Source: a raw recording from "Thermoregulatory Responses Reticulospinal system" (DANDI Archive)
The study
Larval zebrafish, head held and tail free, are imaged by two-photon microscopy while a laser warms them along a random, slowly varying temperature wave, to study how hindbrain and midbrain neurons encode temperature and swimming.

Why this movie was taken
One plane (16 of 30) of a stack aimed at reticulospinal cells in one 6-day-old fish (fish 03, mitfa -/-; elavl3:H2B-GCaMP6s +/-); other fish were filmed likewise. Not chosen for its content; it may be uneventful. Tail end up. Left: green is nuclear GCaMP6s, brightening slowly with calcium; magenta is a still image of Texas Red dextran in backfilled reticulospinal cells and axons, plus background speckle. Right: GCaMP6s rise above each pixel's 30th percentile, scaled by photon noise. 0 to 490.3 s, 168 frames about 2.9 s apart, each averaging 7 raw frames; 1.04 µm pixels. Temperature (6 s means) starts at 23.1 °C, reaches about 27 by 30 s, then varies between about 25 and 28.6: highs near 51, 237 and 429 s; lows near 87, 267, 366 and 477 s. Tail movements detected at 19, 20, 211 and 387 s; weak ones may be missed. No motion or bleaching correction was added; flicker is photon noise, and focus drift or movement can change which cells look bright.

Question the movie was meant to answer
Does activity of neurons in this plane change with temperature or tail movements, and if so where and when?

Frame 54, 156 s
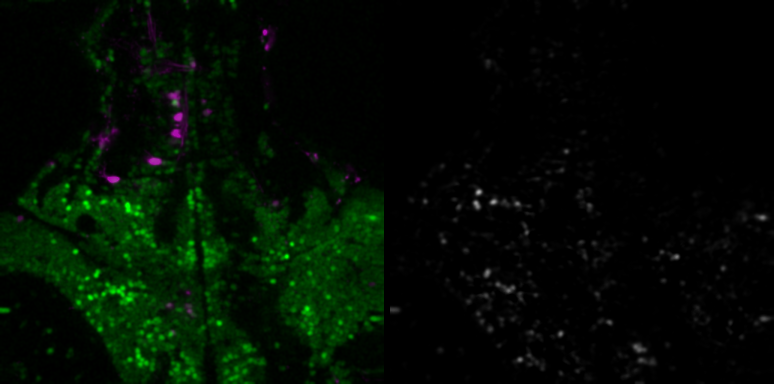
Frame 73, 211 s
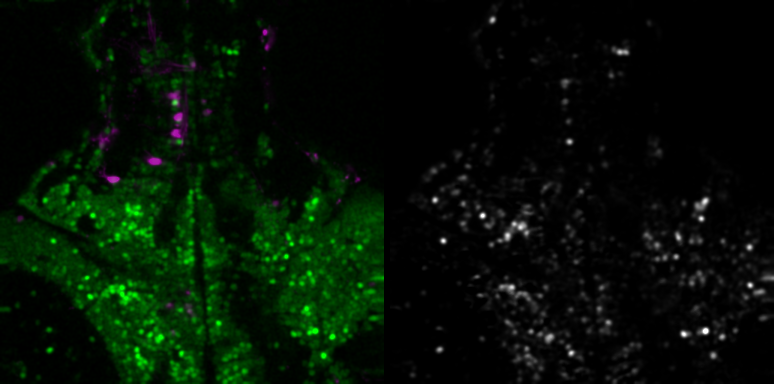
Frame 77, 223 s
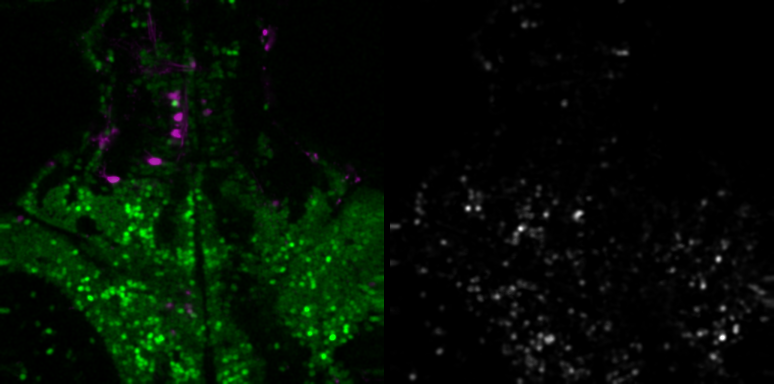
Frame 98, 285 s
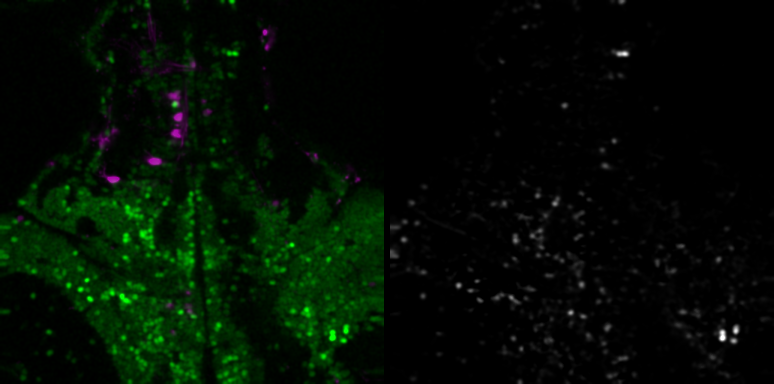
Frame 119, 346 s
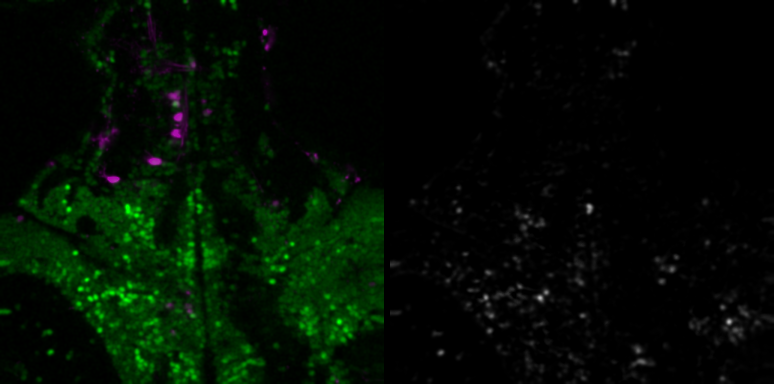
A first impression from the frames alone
A broad swim-like event with no detected swim and no reticulospinal column. At about 247 to 255 s many of the rostral hindbrain nuclei that lit at 211 s brighten again with little tissue shift, and gains outnumber losses. The column seen at every detected swim stays absent. This could be premotor or arousal drive that fails to reach descending neurons, a change of state as the fish cools from its 237 s high, or a weak undetected swim. Activity in the circuit without output would be informative about where swimming is gated.

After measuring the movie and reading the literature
Swim-like brain activity without a detected tail movement
At 247 s, 56 of 94 swim-active cells in one fish brightened with no detected tail movement while two cells on or beside labelled spinal-projecting neurons stayed dark; whether the tail moved could not be checked, and a weak missed swim is the likeliest but unproven cause.

What cannot be tested comes first: the tail trace for 240-256 s is not in these files, so whether the fish moved is unknown and the cause is inferred.

What is seen: hindbrain cells that brighten at detected tail movements (near 20, 211 and 387 s) brightened again at 247 s with none detected. Of 94 cells shared by the 211 and 387 s swims, 56 rose and 7 fell. The pattern matches the 211 s swim (0.50) but not the 20 s swim (0.04). It exceeds all 122 non-event steps, narrowly (0.35 against 0.32) when cells are chosen without the 211 s swim. Shift does not explain it, and a temperature model predicts 2.3 where 9.0 is seen.

The column claim is partly right. Two of two dextran-associated, swim-locked nuclei were flat. But an unlabelled midline nucleus responded at about half size, a continuously active labelled one rose, and 11 of 45 strong swim cells were equally silent, many outside the column. One silent cell had also risen slightly at 232-238 s, and the tissue sat about 0.7 px or more from its position at the detected swims, so defocus of the column is not fully excluded.

Does a silent column mean no swim? Not necessarily. In fish 07, both dextran-associated midline cells were silent at two of four detected movements; in fish 04, 4-6 of 15 unlabelled midline cells were silent at three of five. Against this, none of four dextran-associated cells in fish 05 was silent in any of six swims, and one of the fish 07 movements was weak. The precedent in labelled cells is therefore one fish, two cells and two swims.

Fish 05 has a similar undetected event near 291 s, with 53 of 127 swim cells up and 21 down, but half its midline cells responded. Thus the event repeats in one of four other fish opened, and full column silence in none.

The nearest known work is PMC3752323: ventromedial spinal projection neurons are graded with turn angle and direction. PMC7618495 shows swim types that scarcely use them. The source paper, PMC10310322, detects bouts by a threshold and, in the parts read, does not discuss such events.

My reading is a missed weak or different swim, about 55%. A central motor event that never reached the tail (20%), an eye movement (10%), temperature (8%) and focus effects (7%) remain. The check that would decide it is the 250 Hz tail trace in dandiset 000238 for this plane, and near 291 s in fish 05. As it stands this is a possible new case of swim-dependent recruitment, not evidence for a gate.

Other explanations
1. Central motor or premotor activation that never reached the tail (the first reader's gating idea), about 20%. For: no detected swim, 2 of 2 dextran-associated cells silent, slow pre-rise, dextran cells firing at every swim in this fish and fish 05. Against: the silence also occurs in detected swims of fish 07; (80,180) and (20,102) responded at 0.56 and 0.92 of their 211 s size. Untested without the tail trace or motor nerve recording.
2. Eye movement or another untracked action, about 10%. For: saccade-related cells span rhombomeres 1-8 (PMC8260785). Against: recruited cells are swim cells, about equal on both sides (mean z 4.4 and 3.8). Eyes not recorded.
3. Temperature or cooling state, about 8%. For: follows the 237 s high; a thermal model explains 67% of variance outside events and may explain part of the slow rise. Against: it predicts 2.3 where 9.0 is seen (residual SD 0.47); maximum outside event windows 3.2 despite a hotter 429 s peak.
4. Depth or motion artefact making the whole event, about 3%; defocus hiding only the column, about 4%. Against the first: no shift step, gains far exceed losses, survives shift regression. Against the second: the column patch still correlates 0.944 with its median image, against 0.917-0.928 at swims. Against certainty: z cannot be measured in one plane.

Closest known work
Nearest: PMC3752323 (opened). Ventromedial spinal projection neurons (RoV3, MiV1, MiV2) are graded with turn direction and angle; ablation turns turns into forward swims. Same: a midline reticulospinal group can be quiet in some swims. Differs: fictive swimming with motor nerve recording, mostly visual stimuli. Left as new: only one undetected swim-like event under warming; no new principle.
PMC7618495 (opened): swim types recruit different reticulospinal modules; J-turns spare RoV3/MiV1/MiV2. Differs: tracked tail and eyes, no thermal stimulus.
PMC10545542 (opened): separate V2a reticulospinal groups for forward swimming and steering. Differs: midbrain stimulation, V2a-specific imaging.
PMC10310322 (opened): the source; population classification.
PMC8260785 (opened): saccade-related hindbrain ramps; bears on the eye rival.
PMC6134141, PMC4841782 (not opened): hindbrain activity in swimming larvae; turning region.

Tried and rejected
Whole-event shift artefact. Temperature as full cause. Left-right bias as a sign of a turn: none. Image distortion as a stand-in for tail movement: uninformative, as the detected 211 s swim shows none either. Projection, averaging or excerpting: the movie is one optical plane, not a projection; each frame averages 7 raw frames (2.9 s), which hides order within a frame but cannot create a rise lasting four frames, nor readily hide column signals that lasted about 3-5 frames at 211 s; the right panel's baseline subtraction was bypassed by measuring the green panel. All values come from display-scaled, 8-bit, smoothed frames (gamma undone), so amplitudes are approximate. One plane of 30 leaves most reticulospinal cells unseen. Column silence as proof of no swim: not tenable (fish 07). Fish 01 had only 19 swim cells, a weak test.

